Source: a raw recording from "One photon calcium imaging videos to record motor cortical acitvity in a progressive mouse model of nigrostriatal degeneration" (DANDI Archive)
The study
The authors image primary motor cortex (M1) repeatedly in MitoPark mice, which gradually lose nigrostriatal dopamine neurons, and in controls, during a reach-to-grasp task. They ask how cortical activity and skilled movement relate to declining striatal dopamine.

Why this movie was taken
It is one of many recordings in the longitudinal collection, here a non-parkinsonian control (ncb1907, sex not given) at the 14-week age point. M1 excitatory neurons, listed as layer 5 intratelencephalic, express viral CaMKII-GCaMP6f, which brightens as calcium rises with firing. A head-mounted one-photon microscope views them from the side through a prism lens in the freely moving mouse. Left: fluorescence with out-of-focus glow; vessels look dark. Right: same field, local dF/F minus its 25 px blur, zeroed at each pixel's 25th percentile, -0.3% (black) to +3.2% (white); active neurons appear as bright spots, but motion or vessel-width changes can also mark vessel edges. Field-wide changes are removed on the right. Recorded at 20 Hz; 7 raw frames averaged per frame (about 0.35 s); 171 frames, 0 to 59.45 s, excerpted from a longer recording. No motion or bleaching correction; scale and reach times not given; orientation may be rotated or mirrored.

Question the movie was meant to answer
Which local spots change in brightness, when and where, in control M1 during a reach-to-grasp session, for comparison across ages and with MitoPark mice?

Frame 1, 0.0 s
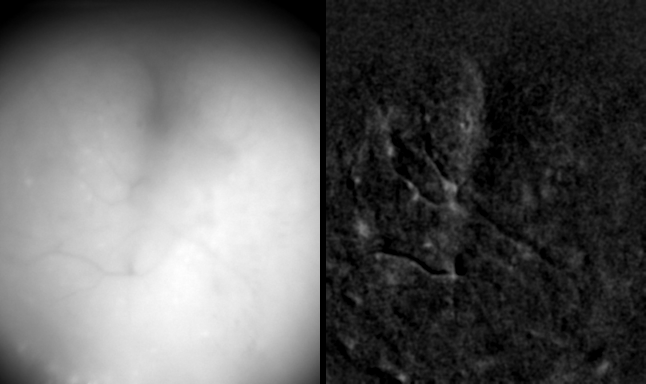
Excitatory neurons of the primary motor cortex, listed as layer 5 intratelencephalic cells, carry GCaMP6f here. These cells link motor cortex with other cortical areas and with striatum, and they help shape reaching and grasping. When one fires a burst, calcium enters through voltage-gated channels and the indicator brightens within a fraction of a second, then fades over roughly a second as calcium is pumped out. Dopamine loss is expected to change how such cells are recruited; this control animal shows the circuit with its dopamine supply intact.

At this moment few neurons stand out as strongly active. The raw fluorescence is mostly diffuse glow, probably from overlapping neuropil and out-of-focus cells, with a few compact points that may be somata. Branching blood vessels absorb light and cross the tissue as dark lines. In the dF/F view, the strongest signals hug these vessels as paired dark and bright borders, which fits tissue displacement or altered vessel calibre better than firing. A rounded, modest brightening away from the sharpest borders, beside the outer end of the lower vessel, is a better candidate for a neuron with raised calcium, but one frame cannot show whether it rises and decays like a transient.

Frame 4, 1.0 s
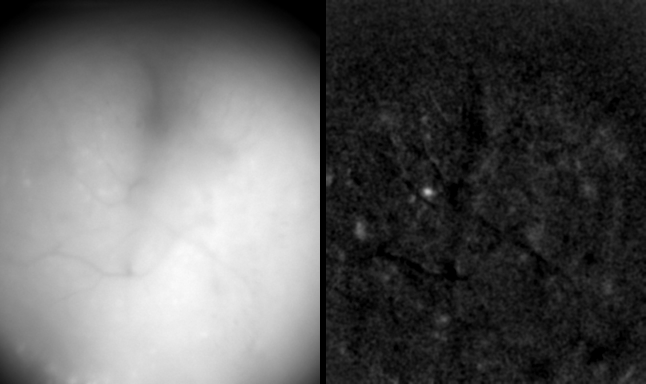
One neuron, lying between the fine upper vessel branches near where they meet, has probably just fired a burst. Its site is barely above background at 0.7 s and is the brightest compact spot by 1.0 s. A rise within one averaged frame fits calcium entering during a few closely spaced spikes and being bound by GCaMP6f. The spot is round and has no matching dark partner, so displacement alone explains it poorly, though the tissue did move at the same time.

Other cells follow different time courses. The candidate beside the outer end of the lower vessel stays raised throughout, suggesting sustained firing or slow calcium clearance, while a weaker spot below the lower vessel junction peaks near 0.7 s and is already fading. Activity therefore looks sparse and staggered, without a shared onset.

The paired vessel borders largely vanish by 0.7 s, which favours brief brain movement over a slower calibre change.

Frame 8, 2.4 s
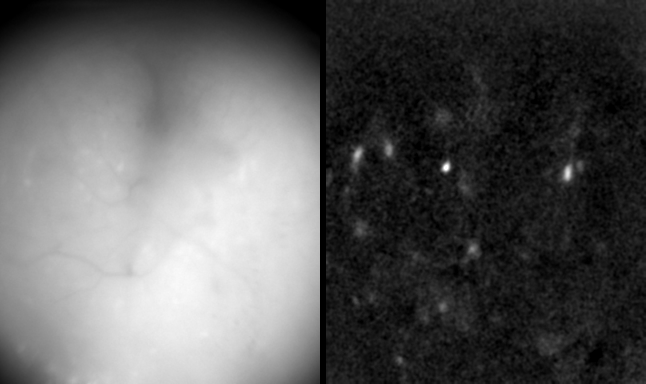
A loosely synchronous group of neurons has now been recruited. Around 2.1 s, a cell beside the upper vessel branches brightens sharply from a faint trace, and cells on both sides of the field begin to rise with it. By 2.4 s the flanking cells are brighter still and another has appeared just above the lower vessel. The compact spots are also visible in raw fluorescence while the vessel borders stay quiet, so calcium entry during firing fits better than displacement. Shared thalamic or cortical input could drive such near-coincident onsets, possibly around a movement, but reach times are unknown.

The neuron active at 1.0 s dims by 1.4 s and is nearly gone by 1.7 s, as expected after a brief burst. The new bright cell lies at a different site, so activity has passed to other neurons. Below the lower vessel, a neighbour of the earlier fading spot stays raised from 1.4 s before weakening. The sparse, staggered pattern noted before now includes a clustered onset.

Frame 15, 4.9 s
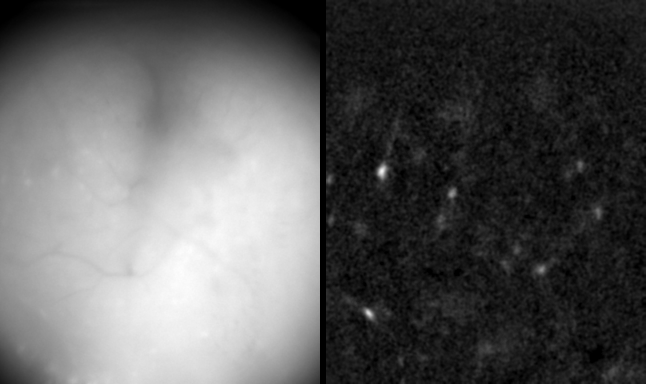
The neurons recruited around 2.4 s fall back toward baseline, and a different set takes over. The cell beside the upper vessel branches dims first. Its flanking partners stay raised until about 3.5 s, and the cell above the lower vessel peaks at 2.8 s. By 4.2 s the field is nearly quiet, so these cells shared an onset but differed in firing duration or calcium clearance.

By 4.5 s, a neuron lateral to the upper vessel branches brightens abruptly, together with a thin process running from its soma. In this side view the process is probably an apical dendrite, with calcium entering through back-propagating spikes or dendritic input. Near the side branch of the lower vessel, an elongated cell that was faint at 4.2 s is bright by 4.5 s. Both stay bright at 4.9 s, when further cells join, one near the upper vessel junction and another beside the lower vessel's opposite arm. This second wave is more staggered than the first; its link to reaching is unknown.

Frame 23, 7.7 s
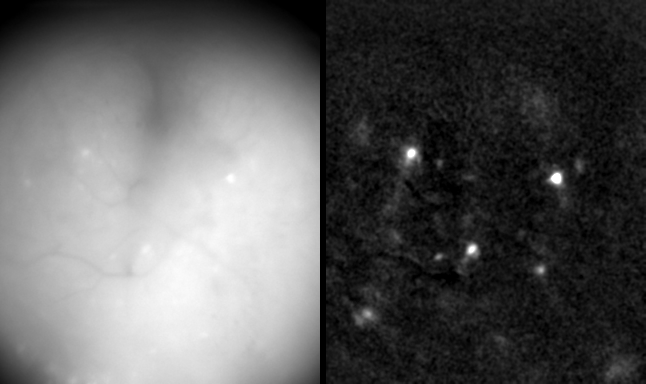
Population activity thins out and then surges, with a third and stronger group of neurons recruited between about 6.3 and 7.7 s. First, the lateral neuron and the cell near the upper vessel junction fade by 5.9 s. The spot just above the lateral neuron is a separate cell: it sits where one of the 2.4 s flanking neurons fired, and it rises afresh to a peak at 5.6 s while the lateral soma is already dimming. A neuron along the rising arm of the lower vessel starts at 5.2 s, is brightest around 5.9 to 6.3 s and is almost gone by 7.3 s, as expected for a short burst followed by calcium clearance.

The new group builds in steps. A far-side cell begins at 6.3 s and climbs steeply from 7.0 s. A neuron beside the upper vessel branches follows from 7.0 s, and a cell just above the lower vessel from 7.3 s, strengthening by 7.7 s. All three show in raw fluorescence, so firing is the likely cause, although the lower vessel's border reappears, hinting at slight tissue movement. Shared input, perhaps movement-related, could link them, but onsets spread over about a second fit gradual recruitment better than one trigger. The cell beside the lower vessel's opposite arm rises again, suggesting repeated bursts.

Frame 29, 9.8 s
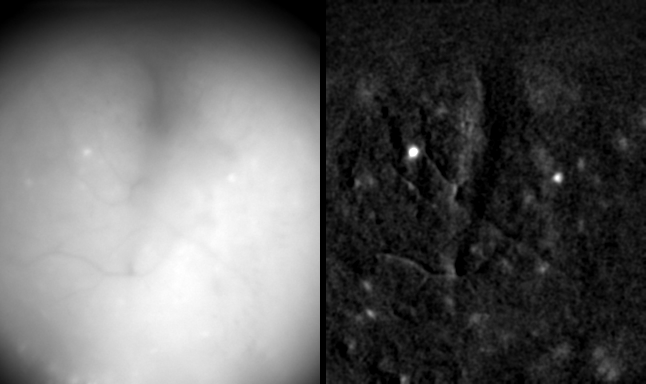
The third group of neurons breaks up as its members stop firing at different times. The cell above the lower vessel dims from 8.0 s and is nearly gone by 9.4 s, as calcium clearance after a short burst would predict. The cell on the far side of the field fades more slowly. The neuron beside the upper vessel branches, a different cell from the one that led at 2.1 s, instead keeps climbing to a peak near 8.8 s and then falls to little more than half by 9.8 s. It looks uniformly bright only because the local-change view saturates; the raw fluorescence suggests firing that accumulates calcium for about two seconds and then slackens.

A process trailing from this soma, faint at 7.7 s, is clearest around 8.0 to 8.7 s and has mostly faded by 9.4 s while the soma keeps most of its signal. It is probably a dendrite; its high surface-to-volume ratio could speed calcium removal, though its weaker signal would also reach background sooner. A neighbour farther up the same vessel branches appears at 8.4 s, peaks at 8.7 s and declines, so recruitment remains staggered.

By 9.8 s, paired borders mark both vessel trees and the large upper vessel together, which favours brain movement, so faint new spots there are doubtful as firing.

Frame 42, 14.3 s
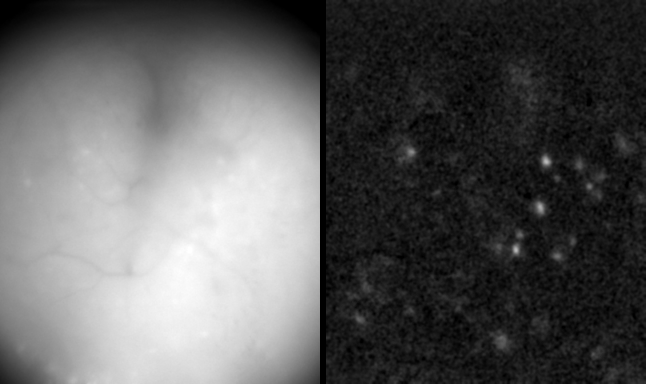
Recruitment shifts from the neuron beside the upper vessel branches to a local group on the far side of the field. That neuron keeps declining, to about 40% of its peak by 11.2 s and a weak remnant by 14.3 s, as expected when prolonged firing slows and stops. Across the field, one cell builds gradually from 10.5 s to a strong signal at 12.6 to 13.6 s, which suggests calcium summing over repeated spikes. A lateral far-side cell climbs from 10.8 s to a strong peak at 12.2 s and then fades. A neighbour is weakly active at 11.2 s, dims, then rises sharply by 12.9 s with a thin process, probably a dendrite, that fades before its soma. Another cell near the lower vessel's rising arm appears by 12.3 s, and a close companion is visible by 13.3 s.

Vessel borders return at 12.9 s, so the brain probably moved then, but these cells stay bright after the borders vanish, which supports firing. A cell at the upper vessel junction also flashes at 12.2 s, bright and compact enough to be a brief burst. Two adjacent cells just above the lower vessel take brief turns at 11.2 and 11.9 s. The spatial clustering could reflect shared input or local excitation, although the onsets are staggered.

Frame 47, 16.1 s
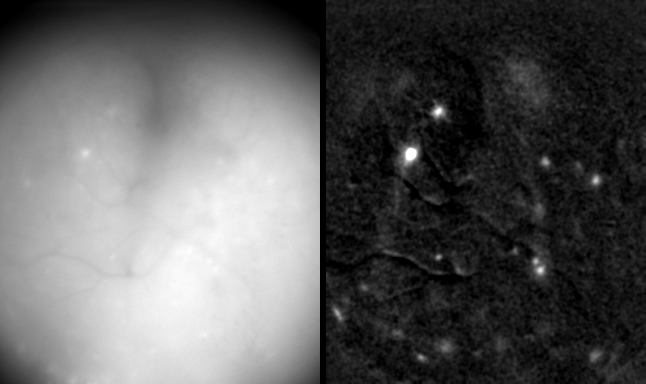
The neuron beside the upper vessel branches is recruited again, with two others, as the far-side group winds down. Its weak remnant grows from 15.0 s into the strongest signal in the field by 16.1 s. The gradual climb suggests repeated spikes adding calcium faster than the cell can clear it. Its neighbour farther up the branches appears at 15.0 s and peaks near 15.7 s. These two were also active together around 8.7 s, so they may share input, though two episodes are weak evidence. A second, more lateral cell above the lower vessel, faint at 14.7 s, is bright by 15.0 s and mostly faded by 16.1 s, consistent with a short burst; the cell above the lower vessel that fired at 2.8 and 7.7 s stays silent.

Across the field, cells near the lower vessel's rising arm fade, while a lateral cell rises from 15.4 s and a close pair brightens by 16.1 s. Vessel borders return at 15.0 s, weaken, then strengthen through 16.1 s as the tissue sits displaced, so faint new spots are doubtful. The two upper cells, however, stay compact and fixed and show in raw fluorescence, favouring firing.

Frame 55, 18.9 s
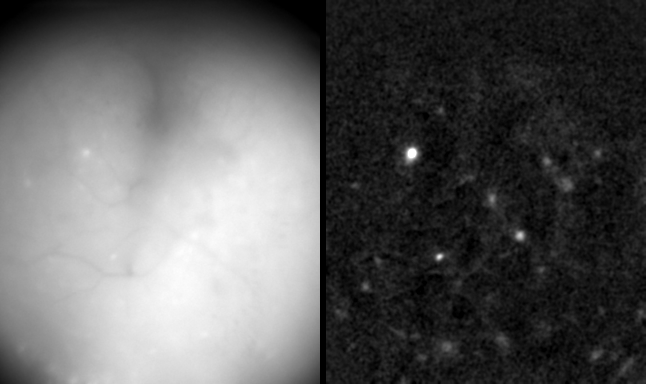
The neuron beside the upper vessel branches loses about a third of its signal and then begins to fire again, while the cells around it turn over. It stays the strongest source, saturating the local-change view, but raw fluorescence falls steadily from 16.1 to about 18.2 s and rises again by 18.9 s. The episode is therefore more likely a series of bursts than one continuous discharge. Its neighbour farther up the branches fades markedly by 17.1 s and is faint by 18.9 s, so any input they share does not set how long each fires.

On the far side, the close pair and lateral cell dim by 17.1 s. Another cell nearer the midline has a second burst near 16.8 s and outlasts them, fading by 18.9 s. A cell below the lower vessel flashes at 17.1 s and is gone by 18.5 s, as after a short burst.

A new, smaller group then starts: the more lateral cell above the lower vessel, last active at 15.0 s, jumps from faint to bright by 18.5 s, and two cells toward the rising arm appear with it and strengthen by 18.9 s. Vessel borders have nearly vanished by then, which favours firing. The vessels stay shifted in the same direction while their borders fade, so slow tissue drift explains most of this change, though a diffuse glow near the large vessel leaves a blood-volume contribution possible.

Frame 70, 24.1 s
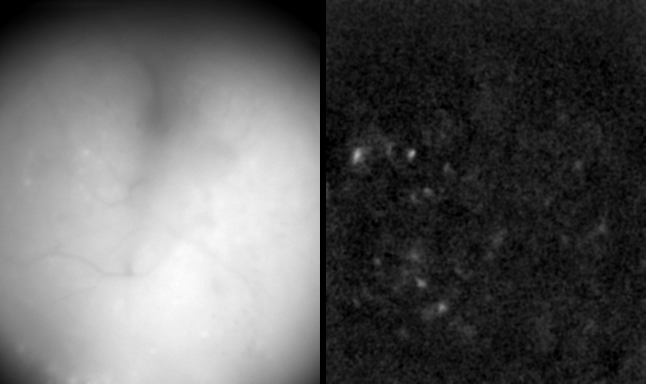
The neuron beside the upper vessel branches completes a fresh burst and then winds down, and a new group starts around it. Its raw fluorescence peaks again at 19.2 s, as high as at 16.1 s, then declines smoothly, halving by about 21.7 s and reaching roughly a quarter by 24.1 s. Brief bursts elsewhere in this field halve in well under a second, so a half-time near 2.4 s probably reflects firing that slows gradually rather than clearance after an abrupt stop.

The smaller group from 18.5 s is mostly faded by 19.6 s, as after short bursts. A far-side cell flares at 19.2 s, and few other cells are active until 21.7 s. Two well-separated far-side neurons then fire in succession, one bright at 21.7 to 22.0 s and the other at 22.4 to 22.7 s. Vessel borders reappear at 22.4 s, probably from movement, but the second neuron remains after they vanish. The neuron that opened the recording at 1.0 s bursts again at 23.4 s.

By 24.1 s, the outermost lateral neuron brightens with a faint process. It is one of the flanking cells of the 2.4 s group rather than the lateral neuron seen at 4.5 s. Weaker spots appear on both sides of the lower vessel, so recruitment has shifted across the field, possibly through shared input.

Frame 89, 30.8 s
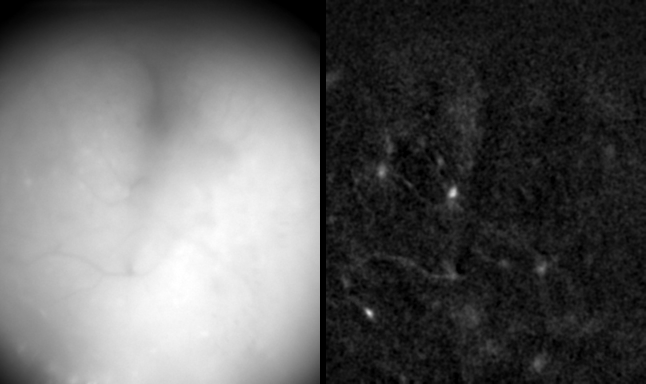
The neuron beside the upper vessel branches ends its long second episode, faint by 26.2 s, and brief bursts then pass among other cells. The neuron between those branches that led the 2.1 s group, barely visible at 24.1 s, fires again and peaks around 26.2 s. As it dims, a far-side neuron flares at 27.3 s, then is weak by 28.7 s, consistent with calcium clearance after short bursts. At 28.0 s a cell near the upper vessel junction and another below the lower vessel flash for about a third of a second, and the cell just above the lower vessel fires weakly at 29.0 s. Between these brief events the field is nearly quiet, so strong common drive is probably absent.

One elongated cell near the lower vessel's side branch is the exception: rising from 27.6 s and bright through 30.8 s, it probably fires repeatedly. A weaker spot beside it is a separate neuron, because it is active from 25.2 s, when the elongated cell is still silent, and wanes as that cell strengthens.

By 30.8 s, the cell near the upper vessel junction brightens sharply again, and the lateral neuron of 4.5 s returns with its process. Vessel borders and a glow along the large vessel also return, so movement or blood-volume change makes fainter new spots doubtful; the compact junction cell is more convincing.

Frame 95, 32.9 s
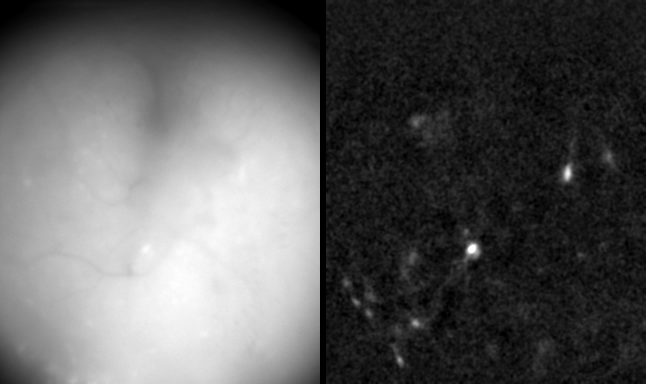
The population falls nearly quiet, then recruits a new, widely spread group within about a third of a second. The neuron near the upper vessel junction stays bright at 31.1 s as the vessel borders weaken, which supports firing, then dims by 31.5 s. A neighbour beside it, the cell that fired at 1.0 and 23.4 s, briefly takes over through 31.8 s, and the lateral neuron and its process fade by then. At 32.2 s the elongated cell near the lower vessel's side branch, itself weakening, is almost the only compact source left.

By 32.5 s, the cell just above the lower vessel and a far-side neuron with a thin process, probably a dendrite, brighten together and grow stronger by 32.9 s. Both show in raw fluorescence without vessel borders, favouring calcium entry during firing. Their near-shared onset suggests common input, possibly movement-related. Small spots also appear around the elongated cell as it dims; most lie at sites active on their own at other times, so they are probably separate neurons. Both leading cells also belonged to the 2.1 to 2.8 s group, so the same neurons may be recruited together again.

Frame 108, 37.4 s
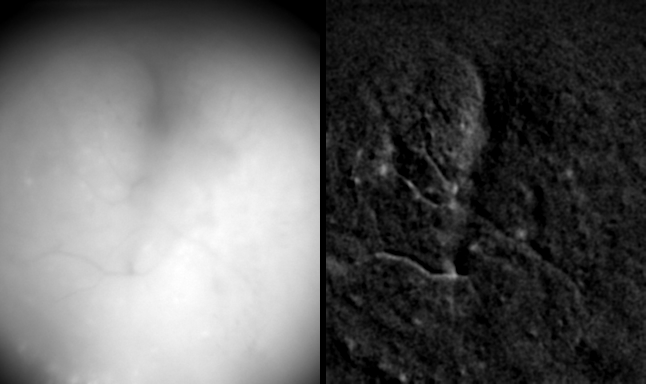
The widespread group breaks up as its neurons fire for different lengths of time, and the population then moves toward quiet. The cell just above the lower vessel dims at 33.2 to 33.6 s, rebounds to a higher level by 33.9 s, holds it until about 35.0 s, then declines smoothly through 36.7 s. A second, sustained burst followed by slowing firing would explain this better than clearance of one calcium load. The neuron between the upper vessel branches, which led at 2.1 s, flashes at 33.6 s and is gone by 35.0 s, consistent with one short burst.

The small cells around the lower vessel's side branch and the outermost lateral neuron strengthen by 34.3 s. With them, much of the early group at 2.1 to 2.8 s has now fired again, which suggests that these neurons share input. On the far side, the neuron with the thin process is nearly silent at 35.0 s, while a neighbour nearer the midline is bright; by 36.0 s their activity has reversed. Such alternation could reflect separate inputs, local inhibition, or simply two short bursts that happened to miss each other.

At 37.4 s, one-sided borders mark all the vessels, so the brain probably shifted. New faint spots, and some apparent losses of signal, are therefore unreliable as changes in firing.

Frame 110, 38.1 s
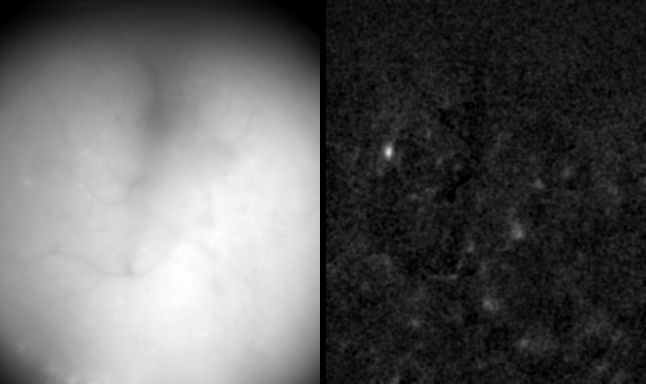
One neuron beside the outer end of the upper vessel branches has probably fired a burst, while the brain settles back into place. The cell has brightened by 37.8 s, when the vessel borders are still strong, and is sharper and the strongest source by 38.1 s, after they have nearly vanished. Displacement alone would have disappeared with the borders, so calcium entry during firing fits better. A weaker spot just below it at 37.4 s is the lateral neuron; it was already raised at 37.1 s, before the shift, so its loss by 38.1 s is probably a short burst ending.

The borders collapse within about a third of a second, which supports tissue movement over slow vessel recovery. With the tissue back, a far-side neuron seen at 37.4 s is visible again; its near-absence at 37.8 s may have been masking rather than a pause in firing. Modest spots below the lower vessel suggest that weak, scattered activity accompanies the single strong cell, without clear group recruitment.

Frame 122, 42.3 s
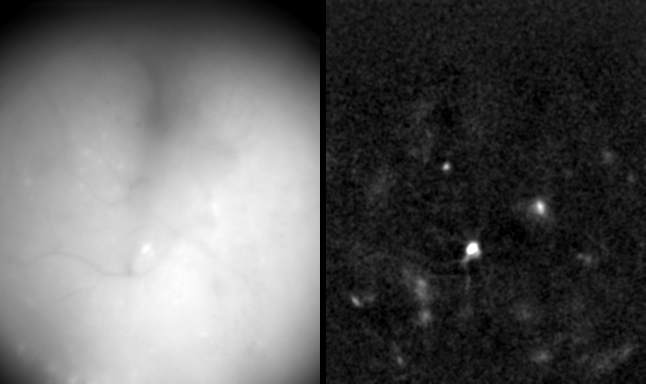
Activity hands over between neighbouring neurons, then builds into a staggered group that peaks in one cell just above the lower vessel. The neuron that led at 38.1 s fades by 39.5 s, as expected after a short burst. The neuron beside the upper vessel branches, which fired for so long earlier, takes over with a brief burst peaking at 39.2 s and then weakens, so the same cell can fire either briefly or at length. A far-side neuron brightens at 38.5 s and is faint by 39.5 s, so recruitment stays brief and scattered until about 40 s.

From 40.2 s the far-side cell that ramped up before 13.6 s rises slowly again and remains strong, probably through repeated firing. The neuron between the upper vessel branches, near the large vessel, flares at 40.6 to 41.3 s and has dimmed sharply by 42.3 s. The cell above the lower vessel is modest at 41.6 s, then becomes the strongest source by 42.3 s, obvious even in raw fluorescence. Thin processes next to its soma are probably dendrites that calcium enters during intense firing. Cells around the lower vessel's side branch join from 41.6 s. Vessel borders stay weak, favouring firing; shared input may contribute, but onsets spread over two seconds argue against one common trigger.

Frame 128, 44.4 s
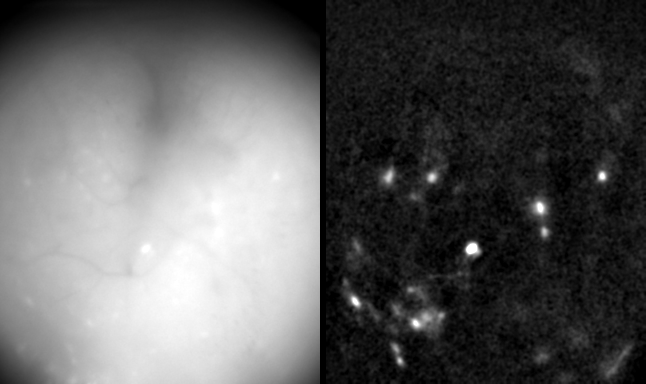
The population builds its staggered activity into a widely spread group, while the neuron just above the lower vessel fires again. That cell's signal contracts by 43.0 s and expands again by 43.7 to 44.1 s, when a thin process beneath it reappears. The paired return suggests a second burst that again drives calcium into a dendrite, although faint vessel borders nearby mean part of this line could be vessel edge. By 44.4 s the process has weakened while the soma stays bright.

One far-side neuron remains bright throughout, probably firing repeatedly, and a neighbour below it joins from about 43.4 s. Two cells by the upper vessel branches and a more lateral far-side neuron emerge near 43.7 s and strengthen through 44.4 s, as the cell near the large vessel falls silent. Cells around the lower vessel's side branch climb more gradually from 43.0 s, consistent with calcium summing over spikes. Shared input, possibly movement-related, could explain the later near-coincident onsets, superimposed on activity already under way.

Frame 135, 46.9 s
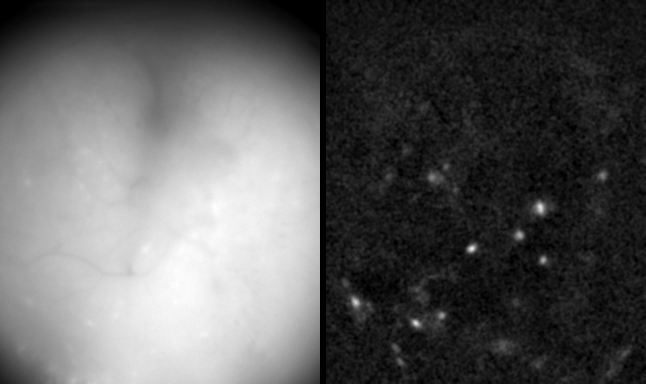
The widespread group loses its drive, while firing passes in sequence among far-side neurons. The two cells by the upper vessel branches and the lateral far-side neuron, which rose together near 43.7 s, stay bright through 45.5 s and dim together by 46.2 s. Shared onset and offset strengthen the case for common input, possibly movement-related. The far-side member also fired strongly at 12.2 s without the other two, so it can be driven separately. A neighbour farther up the branches joins late, peaks near 45.5 s and is nearly gone by 46.9 s, as after a short burst.

On the far side, one neuron stays bright, probably firing repeatedly. The cell below it fades as another, lower still, rises to a peak near 45.5 s; a third, nearer the midline, emerges at 46.5 s and strengthens. The neuron above the lower vessel declines gradually, suggesting slowing firing.

The short strand running from that neuron's soma has gone by 45.1 s, while the soma is still bright, so this probable dendrite lights only during strong bursts. The longer line that spreads along the lower vessel at 46.2 s, as the soma dims, follows the vessel and is more likely its edge.

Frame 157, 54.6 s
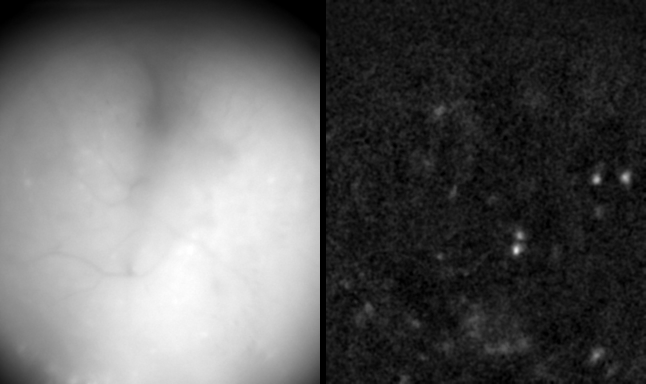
The earlier group runs down to near silence, and a smaller far-side group then takes over. The neuron above the lower vessel and the previously sustained far-side neuron weaken through 49.3 s. A cell near the upper vessel junction flares at 48.3 s, visible even in raw fluorescence, and has dimmed by 49.3 s, consistent with a short burst. Another cell, below the lower vessel's rising arm, follows with a strong peak at 49.0 s and short processes around its soma. Cells around the lower vessel's side branch last longer, but by 50.7 s only the neuron between the upper vessel branches stands out, so common drive has probably dropped. A partner farther up those branches joins it by 51.4 s before both fade.

At 52.1 s a lateral far-side neuron brightens. By 53.2 s it is fading while a close neighbour dominates, and a more medial cell, only weakly active at 47.6 s, fires strongly. By 54.2 s that cell's neighbour and the outermost lateral neuron have joined, suggesting staggered local recruitment with few vessel borders.

The line along the lower vessel brightens at 49.3 s while the soma above it is faint, which marks it as vessel edge rather than dendrite.

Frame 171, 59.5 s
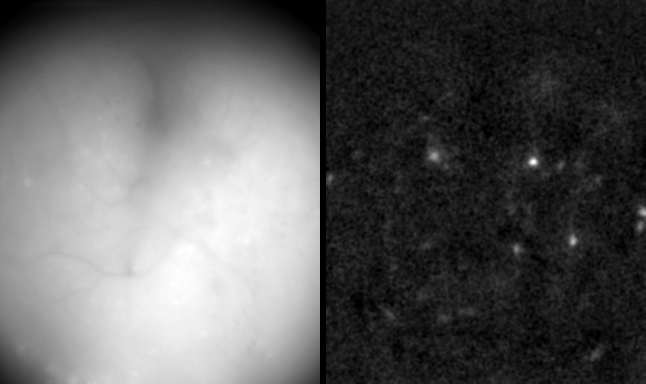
The far-side group peaks and winds down gradually, and firing then passes to other cells. After dipping together at 54.6 s, the medial neuron and one lateral neuron surge together by 55.3 s, while their partners have faded and only flicker back weakly around 55.6 to 56.0 s. The two leaders may therefore share drive that their closest neighbours receive less of. Both then weaken steadily until 59.5 s, when the medial cell is modest and the lateral one barely visible. The lateral leader's signal halves in about 1.4 s, slower than after the brief bursts seen elsewhere, so its firing probably tapers, perhaps as shared input wanes. Vessel borders appear at 55.3 s, strengthen by 56.3 s and mostly vanish by 57.0 s, but the leaders hold position throughout, which argues against displacement.

Two cells among the upper vessel branches flash together by 57.7 s and are faint or gone by 58.8 s, consistent with short bursts. The same pair was active around 51.4 s, so they may share input. Another far-side neuron then emerges and strengthens by 59.1 to 59.5 s, when further cells join on both sides, including one between the two flash sites. The recording thus ends with control M1 still recruiting small, changing groups; their relation to reaching remains unknown.

